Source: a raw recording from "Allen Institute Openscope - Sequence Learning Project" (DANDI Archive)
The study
Head-fixed mice on a running wheel passively watch three 2 s natural movie clips (A, B, C) while two-photon microscopy images four visual cortical areas at two depths each. Random-order sessions come before and after training on a fixed A-B-C sequence. The study asks whether cortical neurons come to predict a learned sequence, and whether this is common to several areas.

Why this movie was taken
It is one of many recordings, not chosen for its content, from a random-order session with no earlier training on record. Awake female mouse 677038, 92 days old, Cux2-CreERT2;Camk2a-tTA;Ai93 (GCaMP6f in upper-layer excitatory neurons, brighter when a cell fires); primary visual cortex, 269 µm deep, 17 min into the session. Left: fluorescence. Right: same field as dF/F against each pixel's clip median, black 0% to white +29%. Flickering speckle is noise. 142 frames, about 0.42 s apart, 0-59.26 s; four raw frames averaged per frame, motion-corrected, smoothed; 1.21 µm pixels. Mean running speed reads 0 throughout. Clips run back to back; grey screens start at 4.8, 14.8, 28.8, 38.8, 46.9 and 54.9 s. Averaging blurs fast events; a steadily active cell may look dark on the right.

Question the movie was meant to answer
Which cells, if any, change brightness, when, and does this relate to the clips or grey screens?

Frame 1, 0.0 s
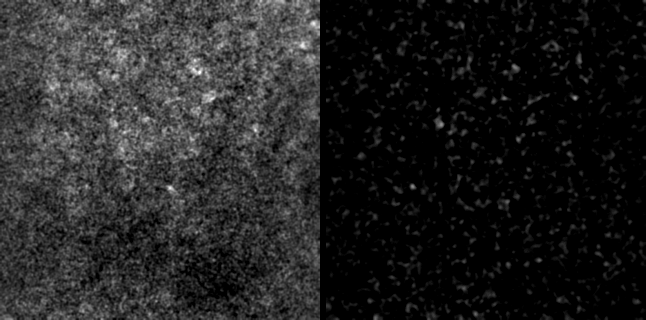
This is a sheet of upper-layer excitatory neurons in the primary visual cortex of an awake mouse, near the base of layer 2/3 or the top of layer 4. These cells receive visual drive from the thalamus and from each other, and usually fire sparsely, each preferring particular image features. When a cell spikes, calcium enters through voltage-gated channels and binds GCaMP6f, which brightens within tens of milliseconds and fades over several hundred as calcium is cleared. A short burst should therefore fill only one or two of these averaged frames. The experiment asks whether particular neurons follow the clips or the grey screens; with no earlier training on record, responses here would reflect ordinary visual drive rather than a learned sequence.

At this moment a clip is on screen, the mouse is still, and the population is mostly quiet. A few compact bright spots stand out from dim, diffuse fluorescence, which probably comes from weakly labelled cell bodies and neuropil. In dF/F, one soma-sized patch, roughly 15 µm across, is modestly above its median, so that neuron may be active or finishing a response. A few smaller spots are fainter and could be processes or noise. One frame cannot tie any of them to the clip.

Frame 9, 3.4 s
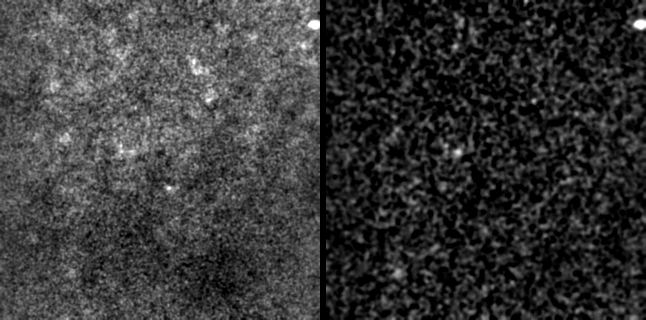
Different neurons now fire in turn as clip A gives way to clip B, as expected if each excitatory cell has its own preferred image features. Around 2.1 s, closely spaced spots at the upper edge of the field brighten, from one cell or an adjacent pair, and have largely faded by 2.9 s. A soma toward the upper right then lights at 2.9 s and is gone by 3.4 s, so each signal probably reports a brief burst. A cell at the right edge behaves differently: it saturates at 2.5 s, dims at 2.9 s and saturates again at 3.4 s, so it probably fires late in A and again early in B. Two other cells rise weakly at 3.4 s.

The whole field also lifts at 3.4 s, about 0.6 s into clip B, perhaps from shared neuropil input, though one event cannot exclude a small focus shift. All this precedes the grey screen, but single events cannot establish clip preference. The patch at 0.0 s was back at baseline by 0.8 s, consistent with a response ending, or with noise.

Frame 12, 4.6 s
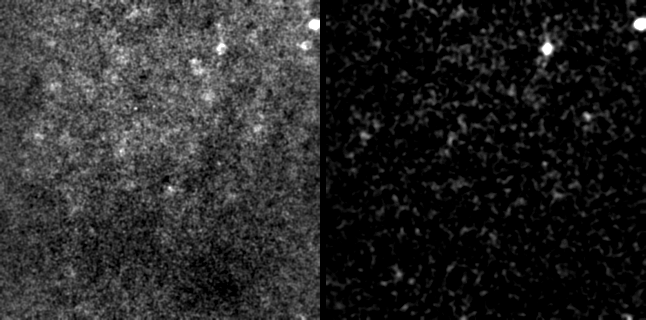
Neurons keep taking turns within one clip, B, which began at 2.8 s and ends at the 4.8 s grey screen. The two cells that rose weakly at 3.4 s now separate: the central one holds through 3.8 s and is gone by 4.2 s, while the one at lower left climbs to a peak at 4.2 s and has mostly faded by 4.6 s. That staggered timing fits cells driven by different moments of the clip, though spontaneous firing could look the same. A soma toward the upper right switches on at 4.2 s and is brighter still at 4.6 s, so it probably keeps spiking or fires a second burst.

The right-edge cell dims at 3.8 s, then saturates again; the tissue barely shifts sideways, so renewed firing is more likely than movement. The diffuse lift drops away at 4.6 s, before the grey screen, so clip offset cannot explain it.

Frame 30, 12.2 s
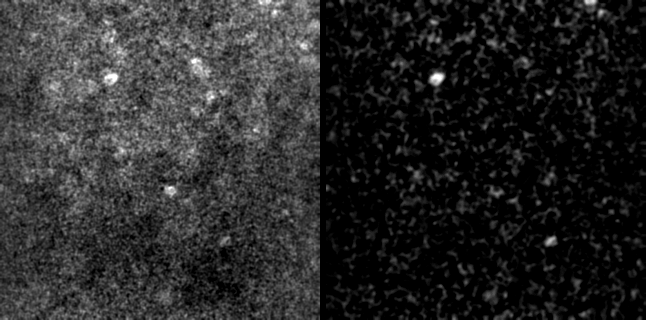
Firing continues through the grey screen and the clips after it, with different neurons taking turns. The soma that fired before the grey screen has faded by 5.9 s, as expected once calcium is cleared, but the upper right-edge cell stays active and at least three left-side somata fire between 5.5 and 6.7 s, so losing the clip does not silence the network. At 7.1 s, 0.3 s into clip A, a new upper-left soma saturates and the diffuse signal lifts for one frame, so an onset response is possible. A soma just above and left of centre then fires at 8.0-8.4 s, late in the clip. By position it was also active at 0.0 s, late in an earlier clip A, a first hint of clip preference.

Activity is almost absent at 9.7 s, so a clip alone does not keep the population active. As a second clip C begins, an upper-left soma fires strongly at 10.9 s, and an upper-field cell with a visible baseline brightens, peaking at 11.3 s. Another upper-left soma fires at 11.8-12.2 s, its darker centre fitting GCaMP6f kept out of the nucleus. A lower-right soma fires at 10.5 s and more weakly at 12.2 s, late in both C clips. A central soma stays bright in fluorescence but flat in dF/F, suggesting high baseline indicator or steady firing.

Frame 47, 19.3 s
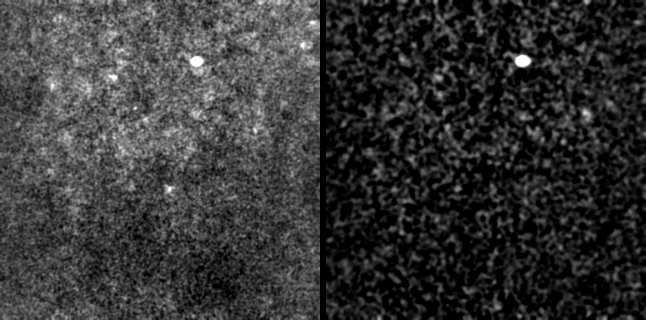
The neurons keep firing in brief, separate bursts, and several fire during a grey screen. The upper-left soma that was bright at 12.2 s flickers at 13.0 s and is dark by 13.4 s, when another near the top edge and the upper right-edge cell are bright. The soma above and left of centre fires at 14.3 s, its third burst late in a clip A. Nearly all are quiet at 14.7 s, just before the clip ends, so clip offset did not cause this lull.

From 15.6 s, 0.8 s into the grey screen, that upper-left soma lights again, peaking at 16.0 s. Its dark frames beforehand point to new spikes, either spontaneous or a delayed response to the screen change. A left-side soma that fired during the first grey screen is active again at 16.0-16.8 s, about as long after the change as before, so it may respond to the clip ending or to grey itself. A right-side soma is also active until 16.8 s.

In clip C, two left-side somata fire at 17.2-17.7 s, and the lower-right soma fires at 18.5 s, late in this C as in both earlier ones. Between 18.5 and 18.9 s, across the change from C to B, the upper-field cell that was active at 11.3 s jumps to saturation and is still there at 19.3 s, a much larger burst. Its onset at the change means neither clip alone can be credited.

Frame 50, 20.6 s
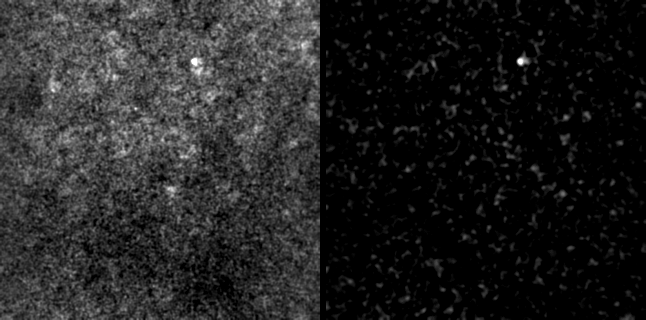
The strongly active neuron is winding down while a few others fire briefly around it. Its soma stays saturated through 20.2 s, but the saturated area shrinks from 19.3 s and only a small core remains by 20.6 s. Calcium from a large burst is probably being cleared, perhaps with some further spikes early on; clipping at +29% hides the true peak and decay.

A left-side soma brightens at 19.8 s and holds at 20.2 s, with a weaker cell below it at lower left. The lower-left cell also fired at 3.8-4.2 s, at the same point of the previous clip B, so that clip's content may drive it. A central soma joins at 20.2 s, with a cell at the right edge well below the right-edge cell seen earlier. All four are down by 20.6 s, so these were probably smaller bursts. The left-side soma has no such match and could be firing spontaneously.

The diffuse signal also drops at 20.6 s, 1.8 s into clip B, just as it did at 4.6 s in the previous B. A repeat at the same point favours neuropil input that follows the clip; a focus shift has no reason to recur there.

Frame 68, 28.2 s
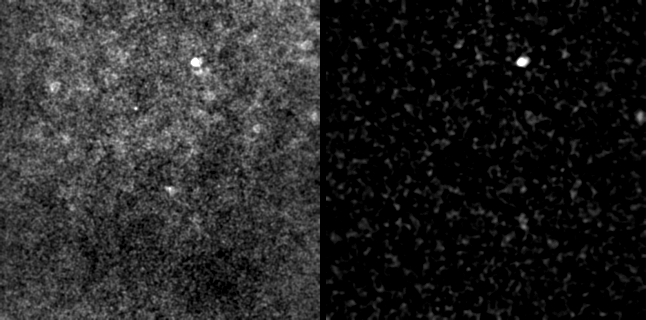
The strongly active neuron recovers fully and then fires another large burst, late in a clip C. Its soma is back at its dF/F baseline by 21.9 s, as expected once calcium is cleared, stays there through 27.7 s, and saturates at 28.2 s, 1.4 s into the clip. Its earlier activity peaked at 11.3 s, early in a C, and at 18.9-20.2 s, from the C-to-B change onward. It was dark at 24.4 s, late in another C. Neither elapsed time nor one clip alone predicts its bursts, so selective but unreliable firing, or spontaneous bursting, would fit.

Other cells fire briefly, some with steadier timing. The soma above and left of centre fires at 22.3 s, late in a clip A for the fourth time, and the lower-right soma at 24.4 s, late in a clip C for the fourth time, so clip content probably drives both. An upper-left soma fires strongly at 24.8 and again at 26.1 s, and a lower right-edge cell, distinct from the first, at 27.3-27.7 s.

The diffuse signal rises early in clip C at 23.1 s and across clip B, peaking at 26.1 s, without strong bursts in most somata, which fits shared neuropil input.

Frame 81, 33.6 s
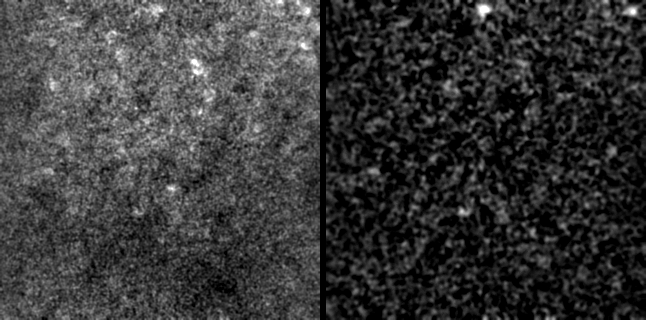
The strongly active neuron ends its burst across the change from clip C to grey. Its soma shrinks to a bright core at 29.0 s and is at baseline by 29.8 s, probably calcium clearance after spikes that began before the grey screen. Two neighbouring upper-left somata brighten at 29.0 s, 0.2 s into grey; one was already rising at 28.6 s, so at least its firing began in the clip. From 29.8 s nearly every soma is quiet. The left-side soma active in the first two grey screens barely stirs, so a grey screen does not always drive it.

In the next clip C, one left-side cell rises weakly at 31.1 s, an upper-left soma fires at 31.5 s, and at 32.4 s a top-edge cell saturates while the lower-right soma rises, as it has late in most C clips. The strong neuron is at most faintly raised then, so its 28.2 s burst does not recur. At 33.6 s, 0.8 s into another C, two other top-edge cells fire strongly, with weaker somata and the highest diffuse signal of this interval.

A spot at the left edge at 29.0 s is probably a separate soma cut by the field boundary, since the lower right-edge cell had already faded.

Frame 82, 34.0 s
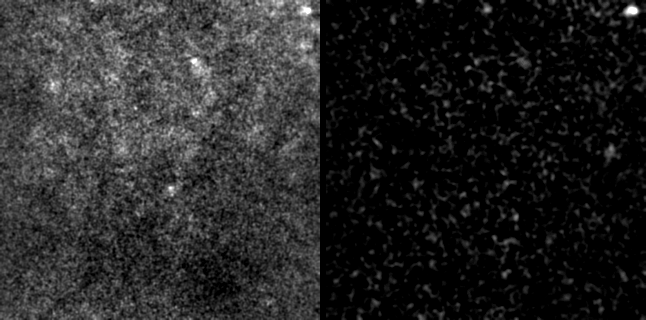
The two top-edge cells now part ways. The one nearer the middle falls from strong to barely above its median within one frame, while the one at the upper-right corner stays saturated over a slightly larger area. The first probably fired a brief burst whose calcium is already being cleared. The second probably kept spiking or fired again, although clipping hides whether its peak rose. Of the weaker somata at 33.6 s, the central one is lost in the background and the left-side one nearly so, while one toward the right edge remains faintly active.

The diffuse signal also collapses across the field, about 1.2 s into the clip if it began near 32.8 s, so neither clip offset nor a grey screen explains it. A brief wave of shared neuropil input may be ending, but a small focus shift could dim everything and exaggerate the weaker cells' fading. The corner cell's persistence against that drop supports real, cell-specific firing, though one event cannot show clip preference.

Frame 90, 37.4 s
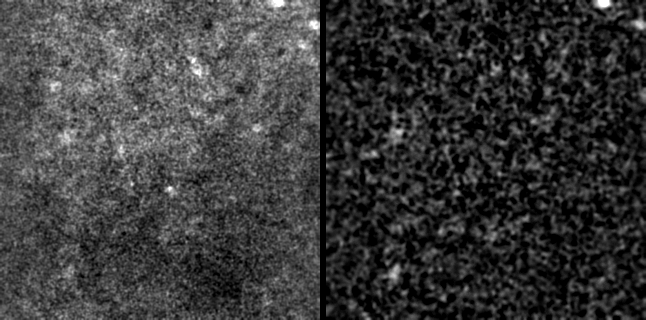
The population empties out across the change from clip C to clip A, then a new set of neurons fires. The upper-right corner cell is back at baseline by 34.5 s, so its firing did not outlast the burst noted earlier. At that moment the lower-right soma saturates, late in clip C as on most earlier showings, and is gone by 35.3 s. An upper-left and a right-side soma flash at 34.9 s, just after clip A begins, but 35.3 and 35.7 s are almost silent, so a new clip recruits few visible cells.

By 36.1 s a top-edge cell, by position the one that saturated at 32.4 s, saturates again and stays bright through 37.4 s, shrinking at 37.0 s. It probably keeps spiking across the change to clip B at 36.8 s. The soma above and left of centre also fires at 36.1 s, late in a clip A for the fifth time.

At 37.4 s two left-side somata and a cell near the upper-right corner rise weakly as the diffuse signal climbs, 0.6 s into clip B. The diffuse signal was lowest at 35.7 s, at a similar point of clip A, and it also rose at this point of earlier B clips. It therefore follows clip content, as shared neuropil input would, rather than any fixed onset response.

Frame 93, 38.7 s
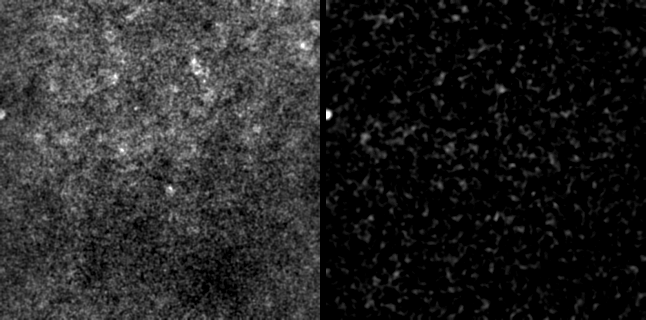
Neurons on the left keep firing in turn through clip B, then nearly all fall quiet just before the grey screen. Of the two left-side somata that were weakly active at 37.4 s, the lower one saturates at 37.8 s, is clearly weaker by 38.2 s and is gone at 38.7 s, as expected for a short burst followed by calcium clearance. By position it also fired at this point of two of the three earlier B clips, at 3.8-4.2 and 19.8-20.2 s, so clip content probably drives it. The upper one never strengthens, so its firing was slight at most. Two other left-side cells brighten moderately at 38.2 s and fade within a frame, which could equally be independent spontaneous firing.

The top-edge cell falls to about half by 37.8 s and to near background by 38.2 s, while the tissue barely shifts, so its spiking has probably stopped. The bright spot at the left edge at 38.7 s is at the place of the 29.0 s spot, probably the same soma cut by the field boundary.

The diffuse signal collapses by 38.7 s, slightly before the grey screen, so lost visual drive cannot explain it. It fell at the same point of earlier B clips, so the network's shared input probably drops with this part of the clip.

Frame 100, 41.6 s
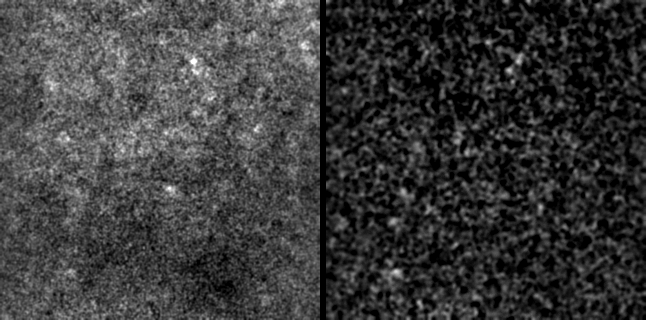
Cells keep firing during the grey screen, so the quiet just before it was not the start of a prolonged silence. A cell near the upper-left corner is faint at 39.1 s and bright at 39.5 s, joined by a soma below it. That soma is faint at 40.3 s but bright again at 40.8 s, so new spikes are more likely than leftover calcium. Farther down the left side, another soma fires strongly at 39.9-40.3 s beside a weaker neighbour, and both are largely faded by 40.8 s.

By position that strong soma also fired about 1.1 s into the first two grey screens, so for it grey, or the end of a clip, is probably the drive. Its weaker neighbour and the reactivated soma above also fired at 5.5-6.7 s, in the first grey screen, which likewise followed clip B. A shared response to B ending is possible, though spontaneous firing could still explain these.

As clip B begins at 40.8 s, no soma stands out at 41.2 s, so its onset recruits few visible cells. At 41.6 s, 0.8 s in, the diffuse signal rises field-wide, as in earlier B clips, which favours shared neuropil input. Only weak patches appear at upper right and lower left, the latter at the place of the cell that fires in B.

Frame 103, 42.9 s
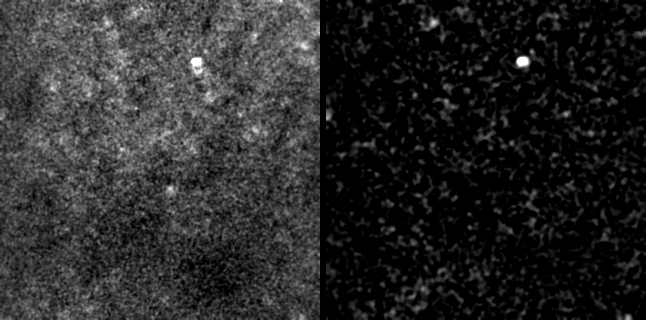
The strongly active neuron, judging by its position and its visible baseline, now fires what looks like its third large burst while its neighbours stay mostly quiet. Its soma is near baseline at 42.0 s, saturates by 42.4 s and is slightly larger at 42.9 s, so calcium is probably still accumulating from continued spiking. Clip B began at 40.8 s, so firing started about 1.2 to 1.6 s into it. The 28.2 s burst came at a similar point of a different clip, C, and no burst came at this point of B at 4.2, 26.1 or 38.2 s. One preferred feature of one clip therefore does not explain its firing; occasional or spontaneous bursting fits better.

The weak lower-left patches at 42.0 s do not persist, and an upper-left soma rises modestly at 42.9 s. The diffuse signal falls sharply then, as clip B ends and C begins, just as it fell late in most earlier B clips. Reduced shared input is the likely cause, and a field-wide dimming cannot produce the strong neuron's rise.

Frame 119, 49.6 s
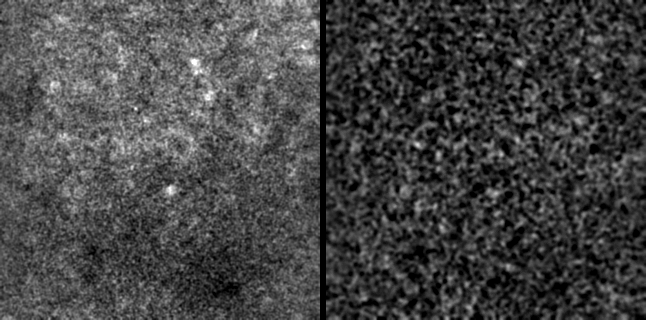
A wide group of neurons fires while the strong neuron's third burst dies away, then activity thins in the grey screen. The strong soma dims by 43.7 s and brightens again at 44.1 s, which clearance cannot do, so it probably adds a few spikes before nearing baseline by 45.8 s. A left-side soma fires strongly at 43.3-43.7 s, early in clip C, with weaker cells around it. It fades by 44.5 s and saturates again at 45.8-46.2 s, in clip A, so it has two separate bursts.

An upper-left soma saturates at 44.5 s and stays saturated at 45.0 s. It began before clip A did at 44.9 s, so it is not answering that onset; a second upper-left soma saturates only at 45.0 s. A right-side cell fires at 45.4-45.8 s, and the soma above and left of centre at 46.2 s, again late in A.

A central-left soma saturates at 47.1 s, 0.2 s into grey, but was already rising at 46.7 s, so its firing began in the clip. At 47.5 s only an upper-left soma with a darker, nucleus-like centre is moderately active. A small signal at 48.3 s comes from the left-side soma that fired in three of four earlier grey screens. At 49.6 s, 0.7 s into clip B, the diffuse signal rises without clear somatic bursts, as in the previous B, which fits clip-driven neuropil input.

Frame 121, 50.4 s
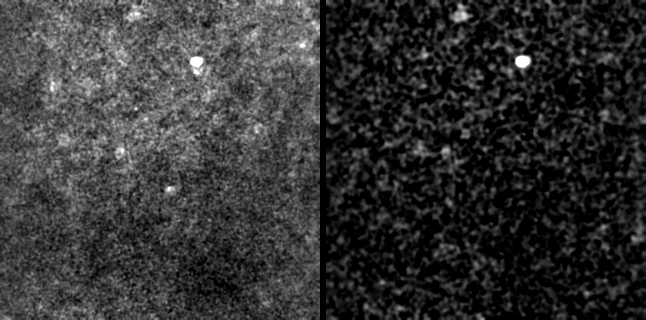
A neuron with a visible baseline fires a large burst in the upper part of the field, and by position it is the strong neuron's fourth. Its soma is near its median at 50.0 s and saturates at 50.4 s, a rise within one averaged frame that fits a rapid spike volley loading GCaMP6f with calcium. Clip B began at 48.9 s, so firing started about 1.1 to 1.5 s into it, close to the point where the 42.4 s burst began in the previous B. Two matching bursts in the same clip could reflect a preferred moment of B. However, the cell stayed quiet at that moment in the B clips at 4.2, 26.1 and 38.2 s, and its 28.2 s burst came in clip C, so any such preference is unreliable.

A top-edge soma rises moderately at 50.4 s, and a left-central one weakly. The diffuse signal falls at the same time, as late in most earlier B clips, probably because shared input drops; general dimming cannot produce these local rises.

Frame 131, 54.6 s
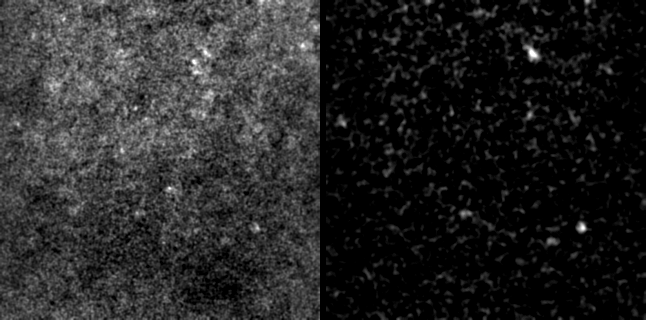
The strong neuron's burst clears, then other neurons fire in small, changing groups through a second clip B and a clip C. Its soma shrinks to a weak core at 51.3 s and is at baseline by 51.7 s, sooner than after its third burst, so fewer late spikes probably followed. It is at most faint at 52.5 s, 1.6 s into the second B, when a burst like that of 50.4 s should show, and dark at 54.6 s. It therefore does not answer every showing of the clip.

At 52.5 s a left-side soma saturates, and a central-left soma and the top-edge soma seen at 50.4 s also brighten. The central-left cell was weak at 51.3 s and undetectable at 51.7 s, suggesting renewed spikes. By 53.4 s these have mostly faded while other left-side somata fire, and by 53.8 s almost all are quiet.

At 54.2 s, 1.3 s into clip C, at least five scattered somata fire together as the diffuse signal rises, the most synchronous moment of this interval. They include a soma just beside the strong neuron and one at lower right, and both stay active at 54.6 s after the diffuse signal has fallen. That persistence marks firing of their own rather than the shared lift.

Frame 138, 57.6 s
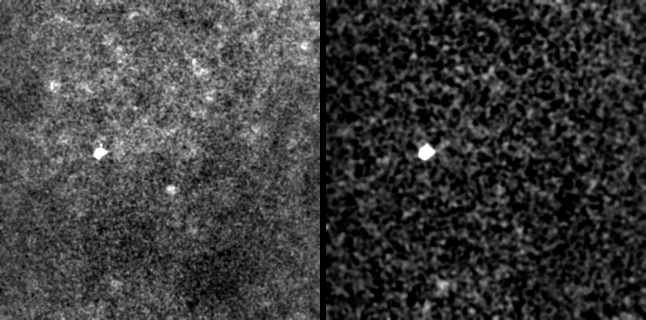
The neurons switch sets across the change to grey, fall nearly silent, then one fires hard as clip C begins. At 55.1 s, 0.2 s into the grey screen, an upper-left soma and one left of centre saturate, while the cell beside the strong neuron fades and the lower-right one is gone. The soma left of centre was already faintly up at 54.6 s, so its firing may have begun late in the clip; the upper-left cell could be late-clip or responding to the change. Both are weak by 55.5 s, as expected for short bursts followed by calcium clearance, and 56.3 s is almost silent. The left-side soma that fired in four of five earlier grey screens stays near baseline this time.

Clip C starts at 56.9 s; a left-side soma begins to rise about 0.3 s in and saturates by 57.6 s, probably through continued spiking. By position it also fired early in the C clips at 17.7, 43.3-43.7 and 53.4 s, but it skipped others and fired in clip A at 45.8 s, so its preference is partial. The diffuse signal lifts from 57.2 s, early in the clip as in several other C clips, consistent with shared visual input; the soma's far larger rise is its own.

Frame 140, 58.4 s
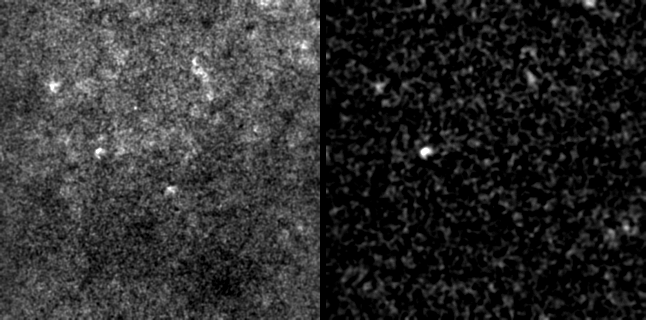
The left-side neuron's burst is ending mid-clip while weaker cells take over in turn. Its soma stays saturated at 58.0 s over a smaller area and shrinks to a bright core by 58.4 s, which fits calcium clearance after most spiking has stopped, though clipping hides the true peak. Its crescent-like remnant could reflect indicator kept out of the nucleus, or just noise.

A top-edge soma fires at 58.0 s and is gone by 58.4 s, when another near the upper-right corner brightens moderately. An upper-left soma, an elongated patch in the upper field and two lower-right spots rise only weakly, while a faint lower-left soma fades.

The diffuse signal falls from 58.0 s, about 1.1 s into clip C, so offset cannot explain it. No burst of the strong neuron appears by 58.4 s, although its 28.2 s burst came at this point of the same clip, so neither elapsed time nor clip content reliably triggers it.

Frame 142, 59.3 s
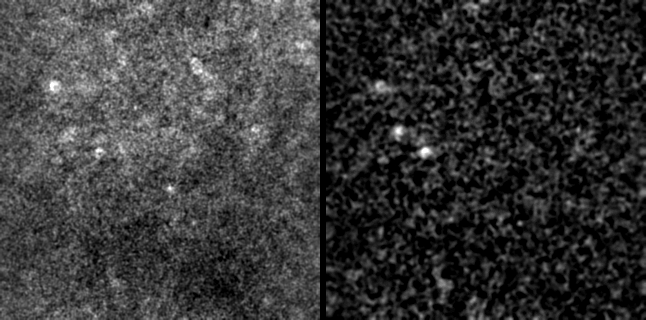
The left-side neuron fires again as the next clip C begins, and a neighbour joins it. Its soma dims to a small patch at 58.8 s, as its first burst clears, and brightens again at 59.3 s; clearance alone cannot reverse like that, and the tissue barely shifts, so new spikes are likely. This is 0.4 s into C, close to where its last burst began in the preceding C, which fits an early-clip response. The adjacent soma up and to its left appears at 58.8 s and holds through 59.3 s, probably with continued spiking. An upper-left soma nearly fades, then returns modestly. The other weak somata of 58.4 s are lost by 58.8 s.

The diffuse signal rises at 59.3 s, so shared input may add to these rises, but the two left-side somata stand well above it. The strong neuron stays quiet. The recording ends with clear cell-specific activity. The best candidates for clip preference are smaller, steadier cells: the soma above and left of centre late in A, the lower-left cell in B and the lower-right soma late in C. The strong neuron's bursts are not tied to one clip.

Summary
Upper-layer excitatory neurons in the visual cortex receive visual drive from the thalamus and from one another. Their spikes admit calcium, which brightens GCaMP6f until the calcium is cleared. In this still, awake mouse they fired sparsely: usually a few somata at a time, mostly for one to three frames, with changing membership. One upper-field neuron with a visible baseline was active at 11.3 s and fired large bursts from about 18.9, 28.2, 42.4 and 50.4 s, returning to baseline after each. At 54.2 s at least five scattered somata fired together. Firing continued in most grey screens, notably at 5.5-6.7, 16.0 and 39.5-40.8 s. A diffuse signal, probably neuropil, rose and fell across the field with the clips.

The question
Yes, for a few cells and for the diffuse signal. A soma above and left of centre fired 1.2-1.6 s into six of seven A clips (for example 14.3 s) and once, more weakly, in B. A lower-left cell fired about 0.6-1.4 s into B in five of seven showings, weakly in one (strongest at 37.8 s). A lower-right soma fired late in seven of the ten C clips shown in full (strongest at 34.5 s). A left-side soma fired about 1.1-1.6 s into four of six grey screens (40.3 s). The strong neuron burst in both B and C and skipped most showings, so its bursts are not tied to one clip. Most other somata showed no clear relation in one minute. Grey screens neither silence nor reliably recruit the population. One untrained session cannot test sequence prediction.

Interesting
1. The diffuse signal depends on the clip. It rises about 3% from 0.4 to 1.6 s into B, rises less and earlier in C, peaks only briefly at the start of A, and stays flat in grey. Two other recordings from this mouse show a similar pattern. Brighter tissue gains more, so uniform screen light cannot be the main cause. Visually driven neuropil is the likely source; neuropil in mouse V1 is known to respond to gratings more reliably than nearby somata (PMC5519560). Confidence is fairly high.

2. Cells that answer one moment of one clip, on most but not all showings, match the precise but stochastic episodes known from mouse V1 during natural movies (PMC8397750). Averaging each cell over the whole session, against shuffled clip orders, would confirm their preferences.

3. The grey-screen soma was strongest after clip B (5.9 and 39.9 s), weaker after A (16.4 and 48.3 s) and nearly silent after C. It might report which clip just ended rather than grey itself. There are only two cases of each, so confidence is low. Sorting all grey screens by the preceding clip would test this.

